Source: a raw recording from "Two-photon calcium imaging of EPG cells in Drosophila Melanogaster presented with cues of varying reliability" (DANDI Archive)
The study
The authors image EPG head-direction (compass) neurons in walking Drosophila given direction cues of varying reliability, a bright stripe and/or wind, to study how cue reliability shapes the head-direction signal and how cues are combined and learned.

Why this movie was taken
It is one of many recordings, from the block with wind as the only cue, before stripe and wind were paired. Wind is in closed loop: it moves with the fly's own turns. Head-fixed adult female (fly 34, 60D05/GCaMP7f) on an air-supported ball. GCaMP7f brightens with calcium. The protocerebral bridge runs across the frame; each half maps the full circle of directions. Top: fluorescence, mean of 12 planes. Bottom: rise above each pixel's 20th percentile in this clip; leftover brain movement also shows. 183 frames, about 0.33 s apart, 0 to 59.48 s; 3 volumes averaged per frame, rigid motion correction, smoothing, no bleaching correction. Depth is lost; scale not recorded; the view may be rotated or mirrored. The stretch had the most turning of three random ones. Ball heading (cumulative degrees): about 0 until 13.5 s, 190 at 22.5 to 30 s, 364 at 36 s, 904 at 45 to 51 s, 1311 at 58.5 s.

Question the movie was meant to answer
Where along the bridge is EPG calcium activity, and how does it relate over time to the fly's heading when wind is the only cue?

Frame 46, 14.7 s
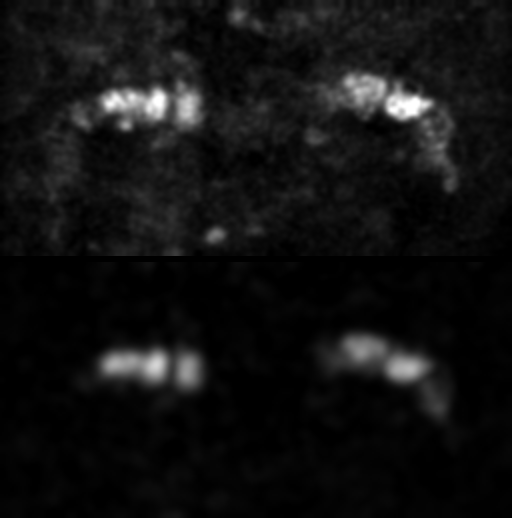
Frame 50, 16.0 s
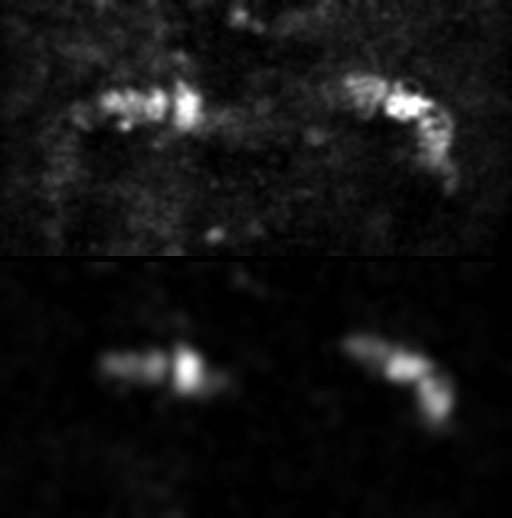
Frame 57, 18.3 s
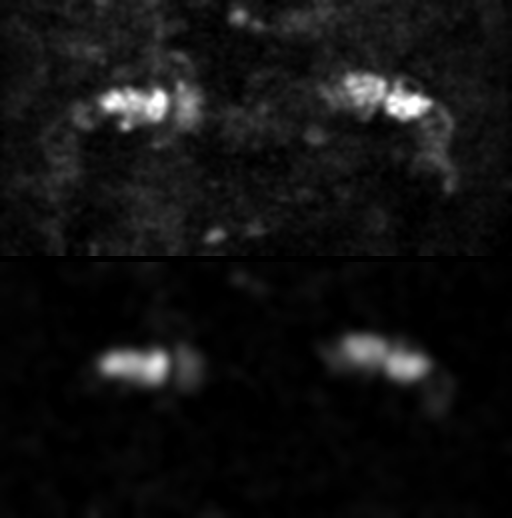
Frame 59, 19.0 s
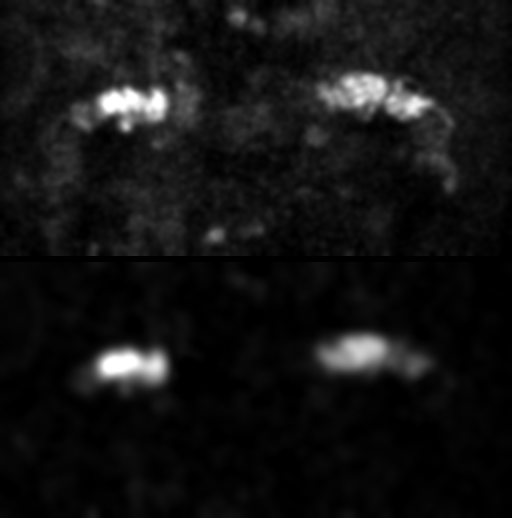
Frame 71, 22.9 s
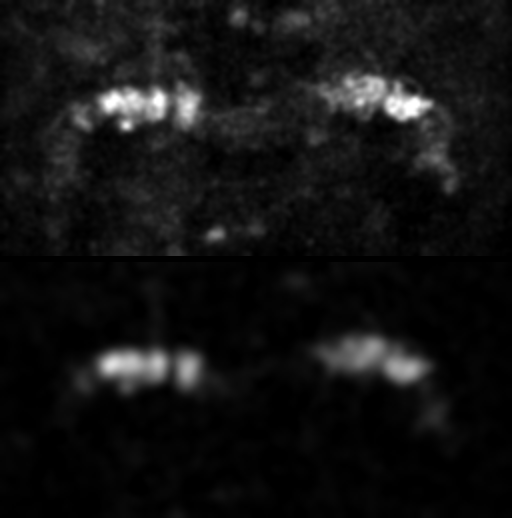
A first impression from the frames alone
Bump position looks more like a leaky, recent-turning-rate signal than an integrated heading. The frames and heading record suggest that EPG displacement follows recent angular velocity. With no net turn, the bump sits or relaxes to the medial-glomerulus/descending-arm pairing (0-13.4 s, 24.5-30.7 s, after 43.5 s). With the brief opposite turn (heading 7 to -32 degrees, 15.0-16.5 s) it sits inward. With fast turning in the main direction it goes outward, farthest near 39.2 s, when heading rises 174 degrees in 1.5 s. When turning slows (heading 659 to 719 degrees, 39.0-40.5 s) it relaxes partly, and it goes out again at 42.8 s when heading rises faster. The inward slide at 33.0 s falls in a slow-turning interval (228 to 249 degrees) and the outward swing at 33.7 s in a fast one (249 to 363). This would join the slides against the turn and the absence of any circuit in one rule: PEN drive displaces the bump, but the ring leaks back instead of storing the result. In established models, uneven or weak recurrence turns a ring attractor into a leaky integrator, but I infer that here. Exceptions are the outward hold at about 35-36 s with no turning, the slide near 22 s during a fast turn, and the outward rebuild from 49 s at rest.

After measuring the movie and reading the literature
Fly's compass signal stalls while the fly turns
In one minute from one fly with only wind as a cue, the brain's compass signal followed a few early turns, then stayed in one region while the fly turned through nearly three full circles, and slid back to its first position in one of three later pauses; whether this is a fading memory of recent turns could not be established.

The tests that would settle the first reader's rule, full-rate heading with turns of both signs across all blocks of this fly, could not be run. The one transfer test I could run came out against it: a leaky signed-velocity model fitted to one half of the clip fails on the other (held-out R2 -0.86 and 0.03).

What is seen is simpler. A compass bump should go round its ring once per full turn. Here, in 1 fly and 1 minute, it does not. I paired the two bridge halves and followed the bump over six visible wedges; the halves agree, r 0.96. The bump first moves with the turns at 13.5-19.5 s (coherence 0.97), though that rests on about four heading intervals. It then stalls: in 11 turning bins starting from the outward zone, 1008 degrees of turning moved it about 20. Both long turning bouts, 36-43.5 and 51-58.5 s, show this.

The picture could mislead, because part of the ring is dim in this view and bright in the same fly's other clip. I therefore simulated a perfect compass seen through the same six wedges. It would still give a heading coherence of 0.91, against 0.14 measured, and its middle wedge would go dark during the turns; the real one stayed lit. Removing a 90-degree sector from the same fly's stripe clip weakens tracking to 0.59-0.85, not to this level. The projection does not explain the stall, but may explain the split activity at 45-51 s.

The leaky description has some support. It fits the whole clip at R2 0.72, above all shifted controls, and just above them after removing a time trend (0.28 against 0.24). But unsigned speed (0.74), a moving/still label (0.76) and elapsed time (0.65) do about as well. The bump returned to its first site in 1 of 3 later pauses, then drifted out again. The single reverse turn did not carry it past rest.

In other movies, 3 of 5 follow heading at unit gain (R 0.87-0.89), including the same fly with a stripe; 2 of 5 are weak. None contains several full turns one way, and some bumps drift at rest.

I favour poor heading encoding with a bump confined to a preferred region, at about even odds. Fits do not favour this over a leak; the stall does. Nearest is Noorman 2024, which predicts preferred sites for discrete rings but not stalling in fast turns. The source paper reports poorly tracking individuals. What is new is one example of the time course; its cause is untested.

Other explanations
1. Leaky signed-velocity integrator (first reader). For: R2 0.72, above all shifts; one clear slide back at rest; the wrong-way inward slide at 31.5-33 s during slow turning. Against: fails transfer between halves, is equalled by unsigned speed, and is contradicted by the 34.5-36 s hold. 15-20%.

2. State-dependent bump (still versus walking, direction irrelevant). For: moving/still low-pass R2 0.76. Against: signed movement at 15-18 s, and unsigned speed also fails transfer between halves (-0.57, 0.08; a check, where the 'abs' column for this test used absolute velocity). 15%.

3. Projection, field of view, averaging or excerpting. The medial bridge is dim here and bright in the same fly's stripe clip. Removing any 90 deg sector from that clip leaves heading R at 0.59-0.85 (full 0.89), so a gap degrades tracking but does not give 0.14; a simulated tracker through the gap gives 0.91. Averaging 3 volumes (0.33 s) is fast enough for about 116 deg/s mean turning, though faster turns within bins are unseen. The excerpt was chosen for most turning and is one minute, so it cannot show how typical this is. 10% for the stall; the position at 45-51 s may well be a gap effect.

4. Heading record or wind out of register. Not checkable; bump changes start with turning bouts at about 14, 31 and 51 s. 5%.

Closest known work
- PMC11537979 (opened, passages; Noorman 2024), the nearest. Same: it predicts that a discrete small ring drifts to stereotyped sites at rest and integrates turns unevenly by position. Differs: its dark-walking flies showed no apparent signature, and above a threshold velocity the bump should not get stuck, while here it stalls at 40-116 deg/s.
- PMC12321575 (opened, passages). Same: individuals with poor heading encoding. Differs: the time course of failure is not described in the passages read.
- PMC5440168 (opened, passages). Same: bump amplitude varies with angular velocity, drift in darkness, weak sporadic bump when P-EN output is blocked. Differs: control flies otherwise track turns.
- PMC9286743 (opened, passages). Same: uneven connectivity impairs integration. Differs: mainly at low velocity.
Left as new: one example of a bump that follows early turns then stalls through fast turning. Seelig & Jayaraman 2015 and Okubo 2020 were searched for but not found, so earlier description there is not excluded.

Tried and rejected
- Heading mod 360 as an anchor: cross-validated R2 -0.05.
- Hidden laps through dim wedges: rejected by the simulated tracker and mid-wedge trace.
- Fourier phase over the whole bridge in the main clip: low strength (0.42), so six wedges were used; it gives a lower leaky fit (resultant 0.73 against 0.92).
- Leak in other movies: unit-gain fit does not improve with leak in 2 of 3 tracking movies; in fly 38 a 64 s leak is equal (0.89 against 0.88). Fly 36 is flat (0.66 against 0.65), fly 32 weak.
- Lagged bump movement against turning: -0.33 at zero lag, but -0.40 at a lag of -2 bins, so no clear lag.
- Outward rebuild from 49 s: starts from a weak split bump, so phase is not interpretable.
- Saturation: under 0.6% of pixels.

